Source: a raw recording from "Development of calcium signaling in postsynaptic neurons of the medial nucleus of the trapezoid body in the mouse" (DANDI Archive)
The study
The MNTB is an auditory brainstem relay of glycinergic neurons, each driven by a giant glutamatergic synapse, the calyx of Held. The authors imaged calcium in slices from mice aged one day to three weeks, spanning hearing onset at about day 12, while applying transmitter receptor agonists or trains of electrical stimuli.

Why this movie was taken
It is one of many recordings made to compare ages and stimuli, not selected for its content. This slice is from a postnatal day 21 mouse (sex not recorded), stimulated electrically at 50 Hz; stimulus times are not stored. Widefield GCaMP fluorescence brightens as calcium rises. Left: fluorescence at fixed contrast, without bleaching correction. Right: dF/F against each pixel's running 40 s median after removing a linear trend, smoothed; black is -2.1%, dark grey no change, white +6.3%. Slow or sustained changes are suppressed there. Paired light and dark edges suggest tissue movement; horizontal bands or uniform shifts may be optical. Motion is not corrected. The clip is an excerpt of 97 frames, 0 to 192.3 s, about 2 s apart, using every second raw frame, so brief events may be missed. Pixels are binned 4x4; scale is not recorded, and the picture may be rotated or mirrored.

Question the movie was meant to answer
Does calcium in the MNTB change during 50 Hz stimulation at this age, and if so where and when?

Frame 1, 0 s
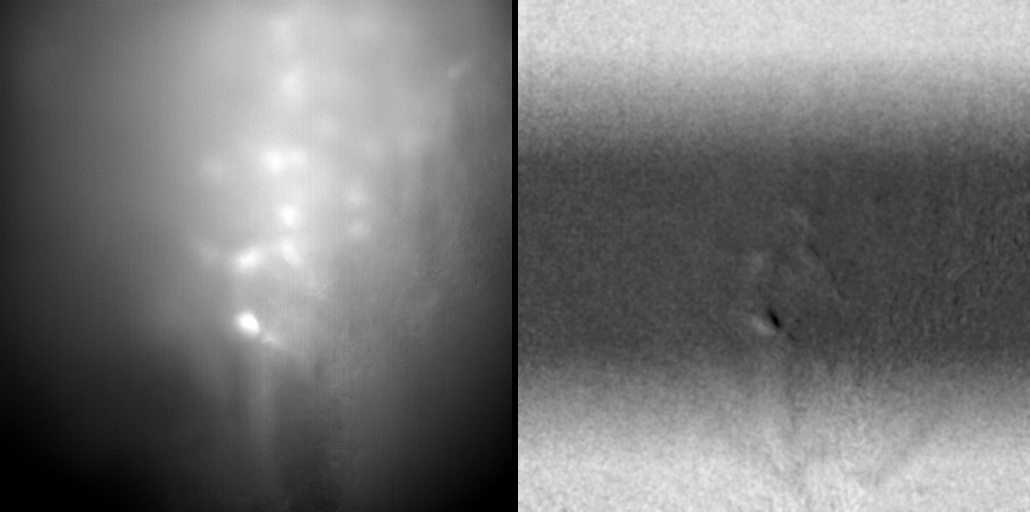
The MNTB relays timing in the auditory brainstem. Its round principal neurons each receive one giant calyx of Held, the ending of a globular bushy cell axon from the opposite cochlear nucleus, and send glycinergic inhibition to neighbouring olivary nuclei. Presynaptic spikes release glutamate onto AMPA receptors, the neuron fires, and calcium enters, mainly through voltage-gated channels and any remaining NMDA receptors. From other work, by three weeks NMDA currents have shrunk, potassium channels keep spikes brief, and calcium-binding proteins buffer entry strongly. The 50 Hz train therefore asks whether this mature synapse, which normally follows far higher rates, still raises somatic calcium enough for GCaMP to report.

At the start, about a dozen compact GCaMP-bright spots, probably somata, stand out from diffuse fluorescence of deeper cells and neuropil. Their brightness may reflect expression, depth or resting calcium; the brightest cell could be loaded with calcium through slicing damage, but one frame cannot tell. No neuron shows a convincing calcium rise: the brightest cell carries a paired light and dark edge, indicating a slight shift of the tissue, and the broad dF/F bands cross the field regardless of cells, so they are probably optical. Whether stimulation has begun is unknown.

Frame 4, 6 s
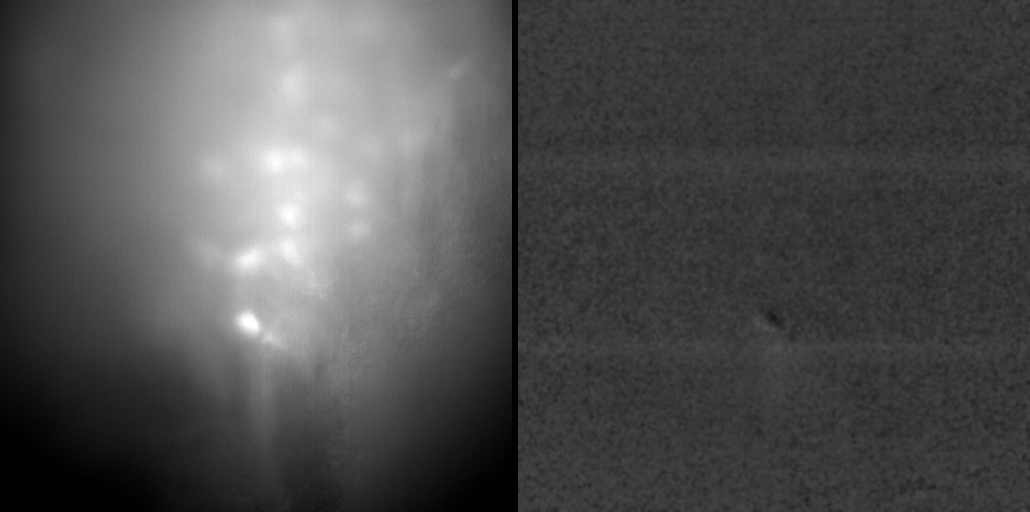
The principal neurons stay quiet over these six seconds: no GCaMP-bright soma rises above its surroundings, and the neuropil shows no spread of activity that would suggest a recruited group of calyces. That fits a nucleus at rest, although the stimulus time is unknown and single spikes could be too small or brief to register. In other work, MNTB firing in vivo is driven by the cochlea and cochlear nucleus. Slicing usually cuts the bushy cell axons from their cell bodies, so silent inputs between trains would be expected.

The paired edge on the brightest cell fades steadily, as do the fainter patches on neighbouring somata, so the tissue is probably settling toward its usual position rather than these cells clearing calcium. The broad bands vanish together between 4 and 6 s, even where there are no distinct cells, which supports an optical origin. This quieter background gives a better baseline for detecting a response.

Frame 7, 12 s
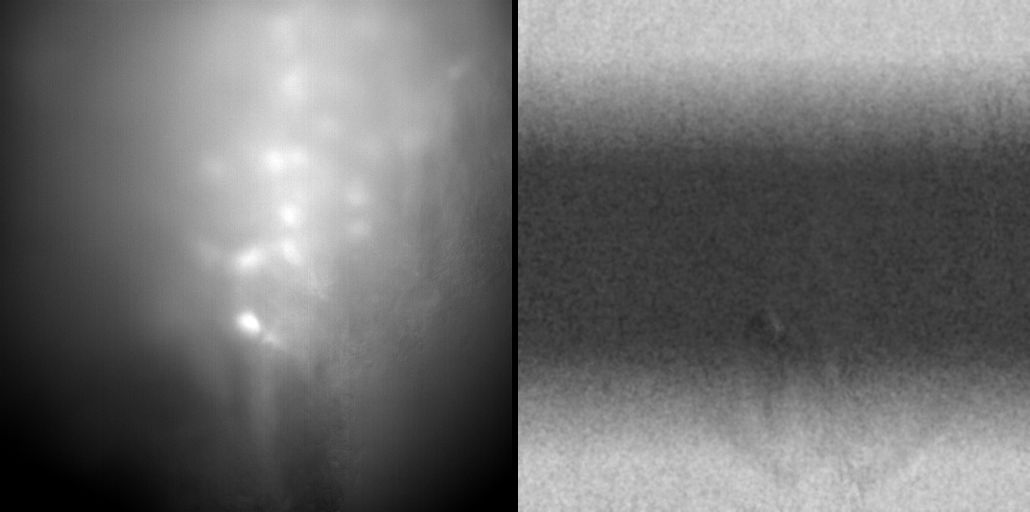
The principal neurons still give no convincing calcium response up to 12 s. The somata in the middle of the field stay at baseline in dF/F, and no soma stands out from its surroundings. The large brightening at 12 s is not a recruited nucleus: it fills two full-width bands, crosses somata, fibre regions and nearly unlabelled tissue alike, and leaves the central cluster out. Calcium entry driven by calyces should instead follow individual neurons and their neuropil, so a change in illumination or camera exposure is far more likely. It could hide a small response in cells under the bands, and it does not time the stimulus.

The paired edge on the brightest cell nearly disappears by 8 to 10 s, then returns weakly with its light and dark sides swapped, so this soma is probably drifting through its median position rather than loading or clearing calcium. Correcting my last note, the tissue has not simply settled, and faint bands were still present at 6 s.

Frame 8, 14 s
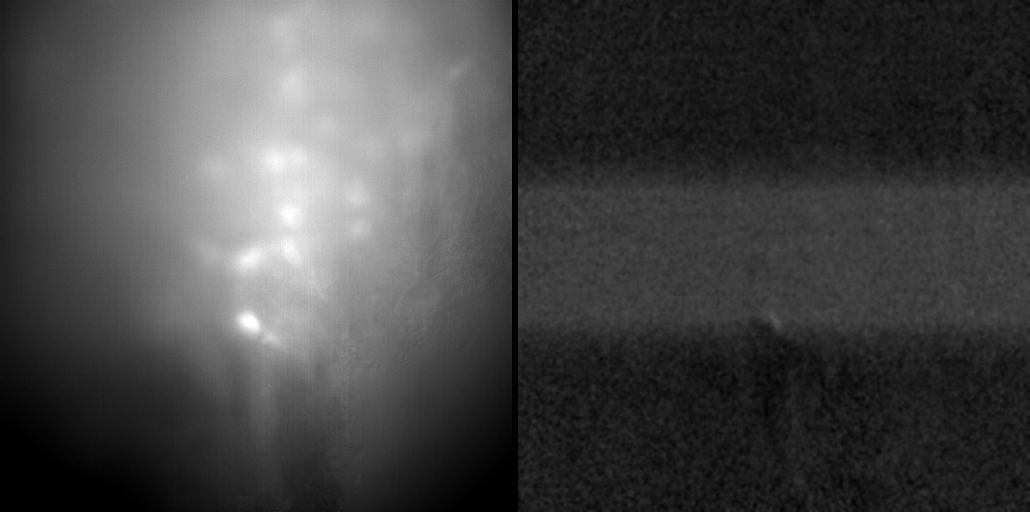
The principal neurons remain without a detectable calcium response at 14 s. The two bands that brightened at 12 s are now slightly below baseline, with nearly unlabelled tissue falling along with labelled tissue, and no soma keeps a raised signal. If calyces had driven a train, the loaded neurons should have dimmed cell by cell as pumps, exchangers and buffers removed calcium, so this reversal supports the optical reading. Speed alone would not settle it, because some GCaMP signals can also decay within 2 s.

The brightest cell keeps its paired light and dark edge in the same orientation, and a thin dark streak marks the fibre-like strip beside it. The soma and strip have probably shifted together slightly; a local calcium fall is less likely. The central somata match their surroundings, so any response there is below detection.

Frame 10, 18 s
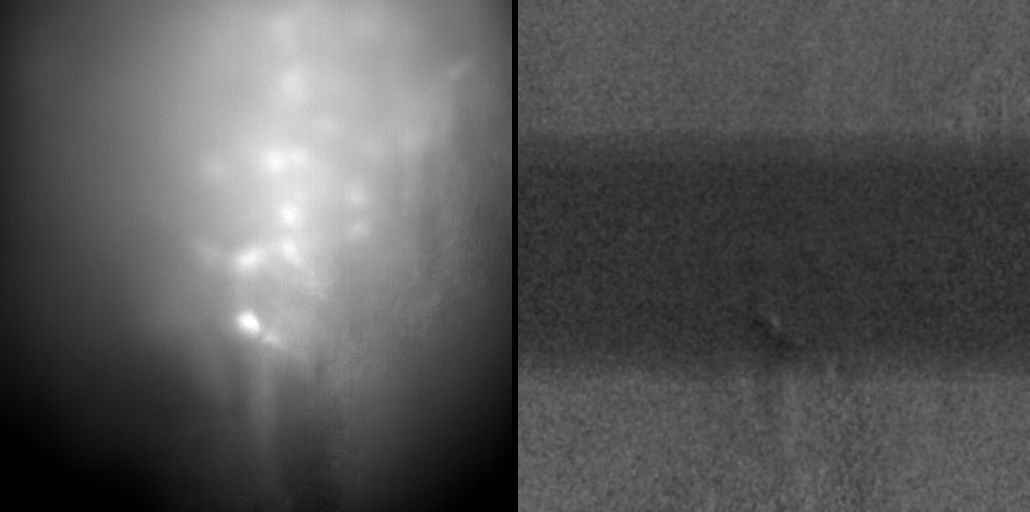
The principal neurons still show no calcium response through 18 s: no soma rises above its own surroundings, and no patch of neuropil brightens as a recruited group of calyces would make it. The outer bands swing from about 1% below baseline to about 1% above it, while the central band dips slightly. The band borders also move across stationary somata, so the upper pair passes from one band to another without any signal of its own. Neurons wired one to one with calyces would not produce such a front, which again points to an optical cause.

The brightest cell's paired edge weakens at 16 s and returns at 18 s in the same orientation, with faint light and dark streaks along the fibre-like strip. Small tissue shifts explain this better than calcium entry. Silence here could mean no stimulus yet, unrecruited axons, or somatic transients diluted below detection by out-of-focus fluorescence.

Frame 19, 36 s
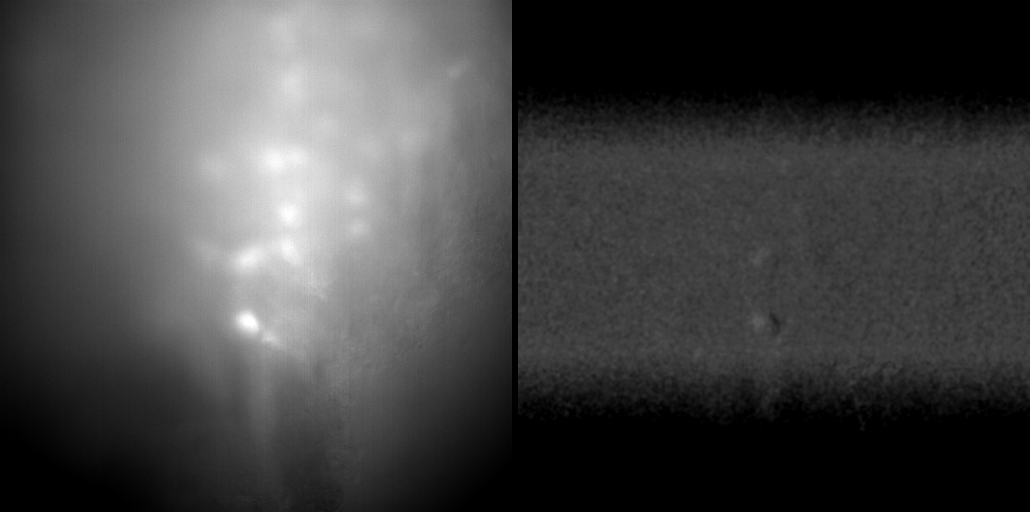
The principal neurons still give no clear calcium response by 36 s, and the strongest local change fits movement of the slice. The brightest soma loses its paired edge by 24 s, then regains it at 30 to 32 s with light and dark sides swapped, and the edge weakens by 36 s. Fine streaks appear at 32 s along the fibre-like strip, as expected if tissue shifted together, perhaps from bath flow or slow relaxation of the slice.

The neighbouring soma deserves more caution. It carries a faint light patch at 32 s, still just visible at 36 s, with little matching dark edge. A small calcium rise is possible, but its timing with the shift makes movement likelier, and no wider group of neurons joins it.

The outer bands brighten strongly at 24 s and fall below the display range at 36 s, while the central somata stay near baseline. Synaptic drive or calcium clearance would not follow those borders, so neither swing times the stimulus.

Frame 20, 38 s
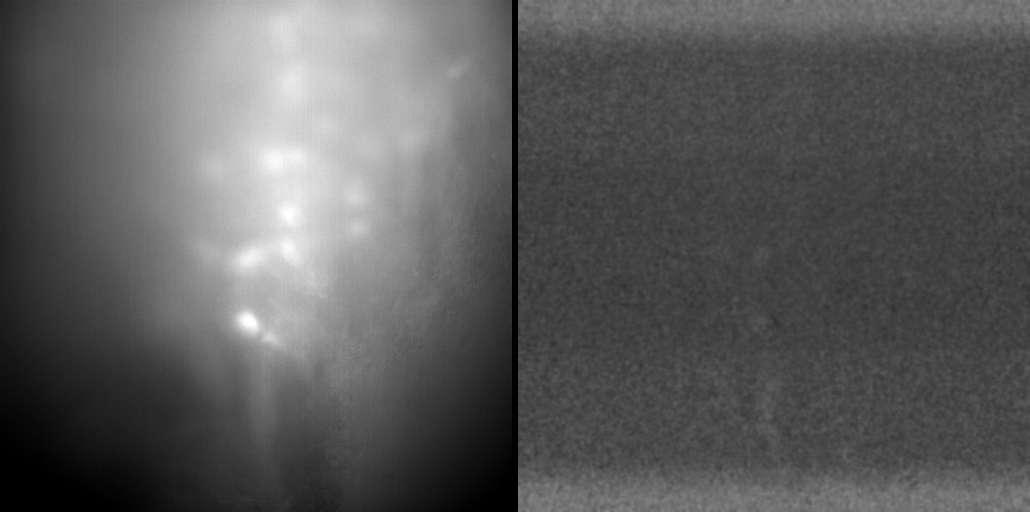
The principal neurons still show no calcium response at 38 s. The neighbouring soma I flagged as a possible small rise fades almost to background just as the brightest cell's paired edge weakens in the same orientation. That shared timing favours the slice easing back toward its median position over calcium being cleared from one cell, although clearance within 2 s cannot be excluded.

A faint light streak lies along the pale, fibre-like strip running away from the brightest soma. Calcium in a labelled process or axon bundle could do this, but the streak is barely above the noise, was hinted at in the same place at 36 s, and has no active soma at its end, so a small shift or focus change is likelier.

The outer tissue swings from below the display range to above baseline within one interval, labelled or not, which again fits an optical cause rather than synaptic drive. The central somata, clear of that swing, remain the best test, and they are quiet.

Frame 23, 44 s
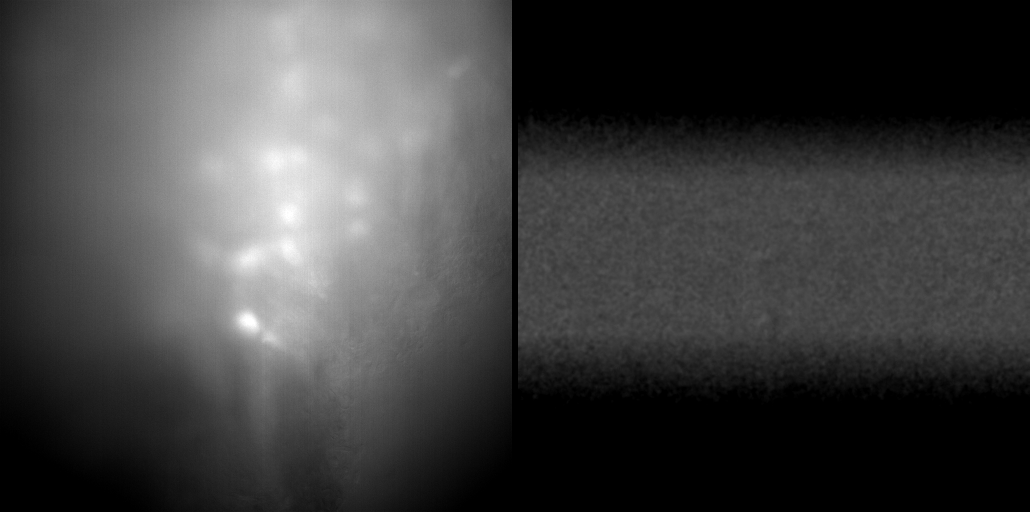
The principal neurons remain without a detectable calcium response through 44 s. The frame at 40 s is a good test, because the bands almost disappear and the whole labelled group can be compared on one even background: no soma or patch of neuropil stands out. The streak along the fibre-like strip is also gone at 40 and 42 s, which fits a small shift better than sustained calcium in a process or axon bundle. At 44 s most of the strip is hidden under a dark band, so it cannot be followed further.

The brightest cell's edge is lost at 40 s, reappears faintly at 42 s with light and dark sides swapped, and is barely visible at 44 s. Small back-and-forth movement of the slice, near the noise level, explains this better than calcium entering and leaving one soma.

At 44 s the outer tissue drops below the display range, including the uppermost somata and nearly unlabelled tissue. Calcium clearance would need a preceding rise in those cells, and none was seen, so this is probably optical. The central somata stay near baseline, but the outer ones cannot be judged in this frame.

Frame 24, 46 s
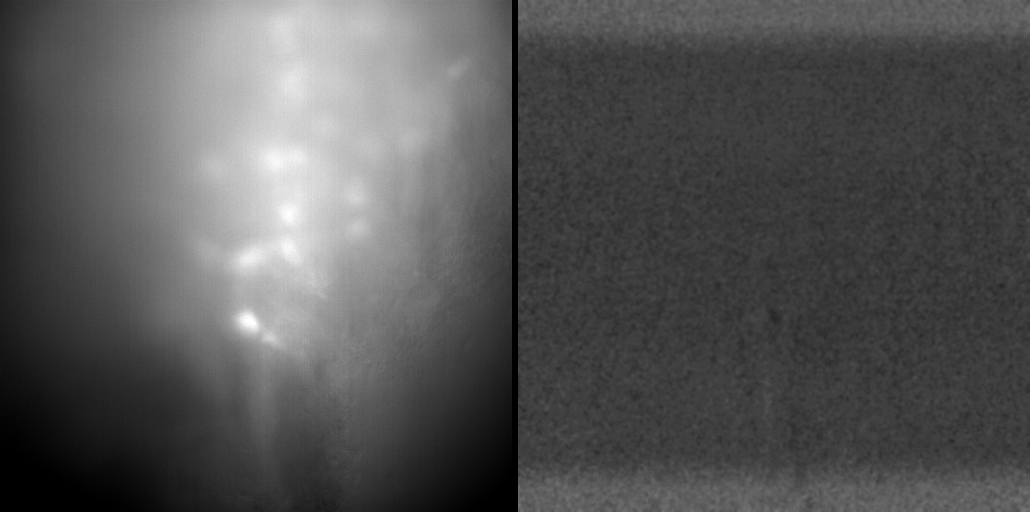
The principal neurons still show no calcium response at 46 s. The uppermost soma lies across the edge of a light band and is hard to judge, but the somata below it, which fell in the dark band at 44 s, now sit on a nearly even background and match the tissue around them. A calcium load large enough to outlast the 2 s gap would probably have left some soma brighter, though a brief transient could have been missed. The central somata are slightly below baseline, but so is the cell-poor tissue beside them, so this is probably optical and not calcium clearance.

The brightest soma keeps a small dark spot on one edge, where a faint dark edge lay at 44 s, while its light partner has almost gone. A local calcium fall is possible, but a slight shift or focus change is likelier. The fibre-like strip, hidden at 44 s, again carries a faint light streak. With a weak dark streak nearby and no active soma at its end, movement remains the better explanation.

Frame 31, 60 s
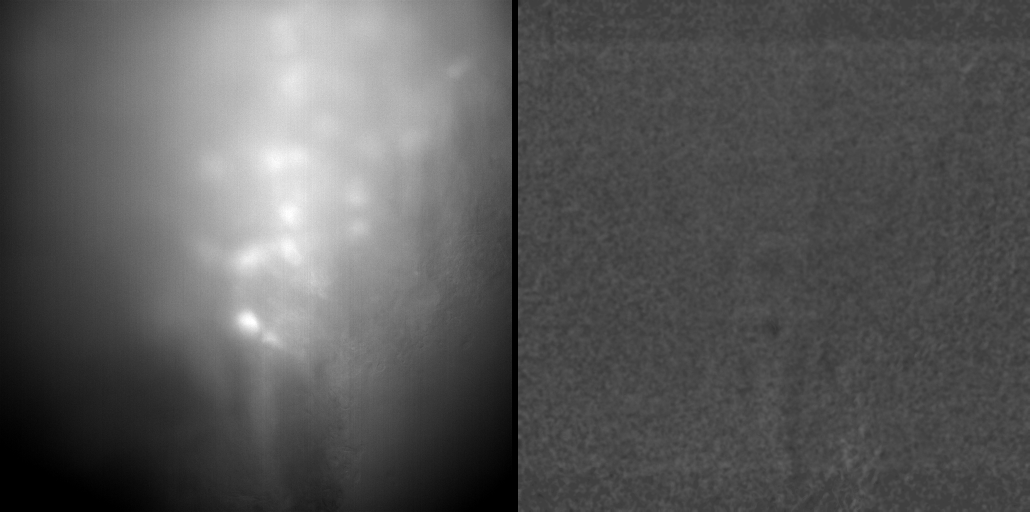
The principal neurons still show no detectable calcium rise through 60 s. At 48 s, and again at 56 to 60 s, the bands are weak enough to compare upper, central and lower somata on a fairly even background, and no soma or patch of neuropil brightens. This extends the negative result to nearly the whole labelled group, although transients shorter than the sampling gap could be missed.

The only local changes are small decreases. The brightest soma has a dark patch at 56 to 60 s, with a thin light edge at 58 s, and the soma pair above it dims faintly at 56 s. Calcium falling below rest is possible, but no rise came first. By 60 s fine light and dark relief also appears in the fibre-rich tissue and around the elongated bright structure at the far edge of the group. Such widely separated changes suggest that the slice shifted slightly, perhaps also in focus.

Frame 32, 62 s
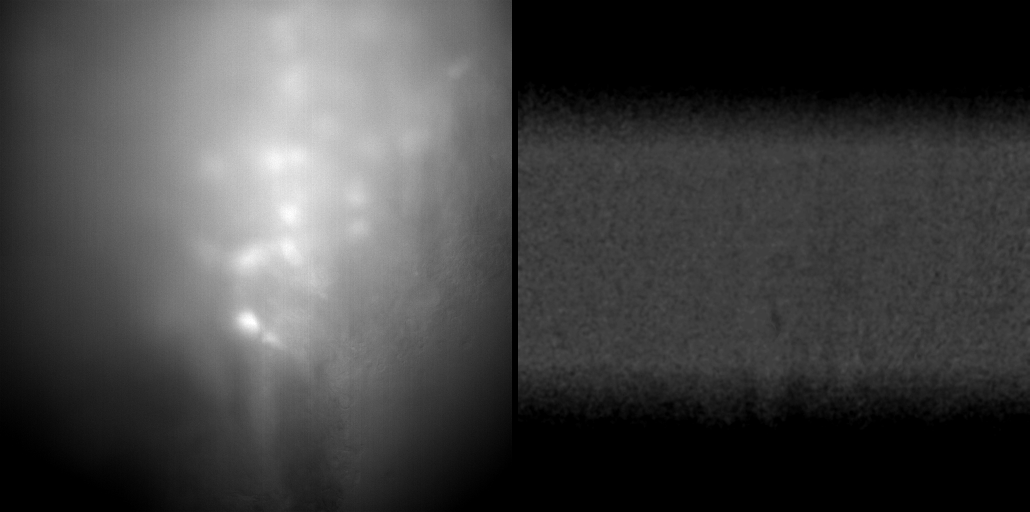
The principal neurons in the middle of the nucleus still show no calcium rise at 62 s: the central cluster and the soma pair above it match the tissue around them. The brightest soma's dark patch shrinks to a thin dark streak along the side facing its neighbour, while most of the cell body returns to baseline. Calcium recovering throughout the cytoplasm should not leave such a narrow rim, so a slight shift of the slice remains the better explanation.

The uppermost somata and the far fibre tissue fall below the display range together, labelled or not, and cannot be judged here. Where the lower band begins, the pale fibre-like strip dims less, in proportion, than the darker tissue beside it. A similar absolute loss of light everywhere would do that, which probably points to stray light or a camera offset, although the strip was already faintly light at 60 s. Calcium leaving cells would not explain loss from nearly unlabelled tissue.

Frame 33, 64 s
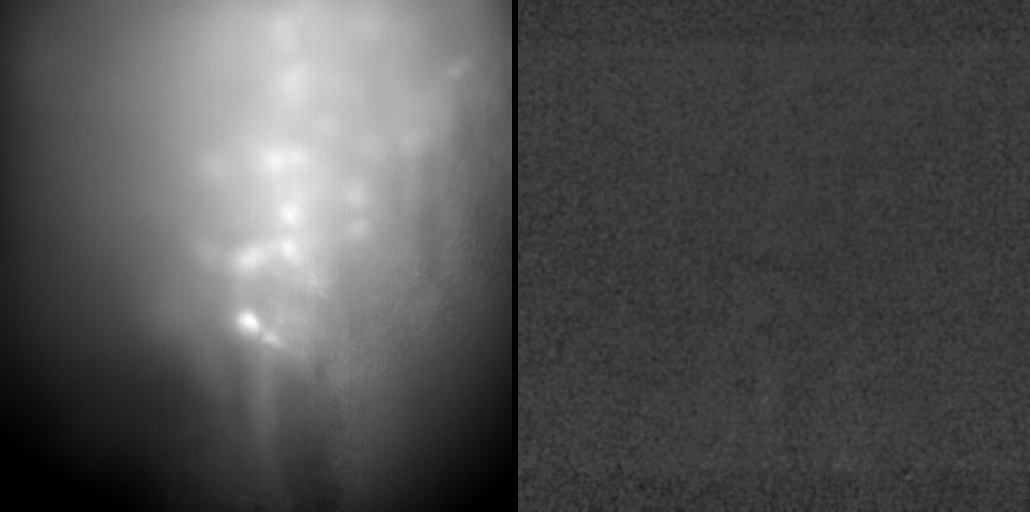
The principal neurons show no calcium rise at 64 s. The bands have almost gone, so the uppermost somata, hidden at 62 s, can be judged again, and they match the surrounding tissue. Their quick return to baseline together with nearly unlabelled tissue fits an optical loss, not calcium being cleared and restored.

The brightest soma has almost lost its dark rim, as expected if the slice eased back toward its median position. Part of this cell looks unusually smooth in dF/F because it sits exactly on its running median. The cell has been fading slowly in raw fluorescence, and a steadily fading cell stays on its own median, so a slow or sustained calcium change there would be suppressed and its quiet centre is weak evidence of silence. A brief rise should still have shown.

The pale fibre-like strip stays faintly light although the lower band has gone, so stray light or a camera offset cannot be its whole explanation, as I suggested at 62 s. Slow movement or focus drift is likelier than axonal calcium, since no connected soma brightens.

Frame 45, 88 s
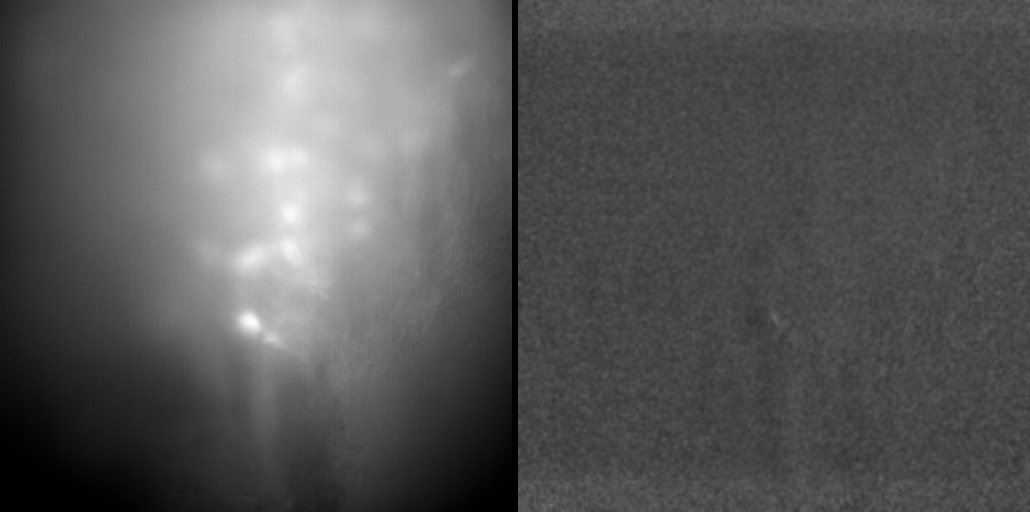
The principal neurons still show no convincing calcium rise through 88 s. The frame at 84 s is a good test: apart from the outermost strips the background is nearly even, and neither the central somata nor their neuropil stands out, although a transient between frames could be missed.

The largest local change, at 72 to 74 s, is the slice moving. The brightest soma, the soma pair above it and the fibre-rich tissue all gain light and dark relief together, which is almost gone by 76 s. By 80 s the brightest soma's edge has swapped sides, and by 86 s it has swapped back, lighter toward its neighbour. At 88 s the fibre-like strip carries a paired edge in the same direction, which strengthens movement over axonal calcium.

At 88 s most of the field lifts slightly, including poorly labelled tissue, while the labelled column lifts no more than its surroundings. Calcium entry driven by calyces should favour labelled neurons, so this is probably optical and does not time the stimulus.

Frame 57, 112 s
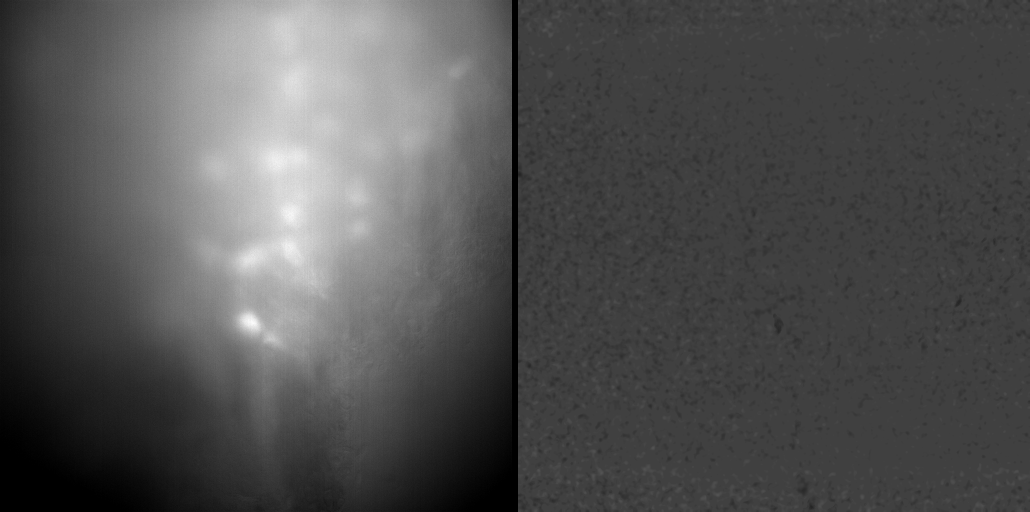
One principal neuron probably responds here, and a second may join it. The uppermost soma starts to brighten at 92 s and peaks at 96 s, about 0.4% above the tissue around it. The excess halves by 98 s and has mostly faded by 106 s. One member of the upper central pair follows a similar course from 94 s, peaking near 0.3%. Both rise as whole cells without a dark partner, and the course survives allowing for tissue shifts. A spike train driven by the calyx could load these somata over a few seconds, with pumps, exchangers and buffers then clearing the calcium.

A broader haze rises with them, strongest in poorly labelled tissue far from the column. Axons and neuropil could contribute, but a change in light, tissue swelling or focus could produce it too. Two other slices recorded over the same stretch, one from a week-old mouse at 100 Hz and one from another three-week mouse at 50 Hz, also brighten from about 92 s. That makes a shared stimulus time plausible, although none is stored.

Refocusing remains the main alternative, because the slice moves: the brightest soma's edge swaps sides by 98 s. The almost featureless field at 108 to 112 s is weak evidence of silence, since slow changes stay near the running median.

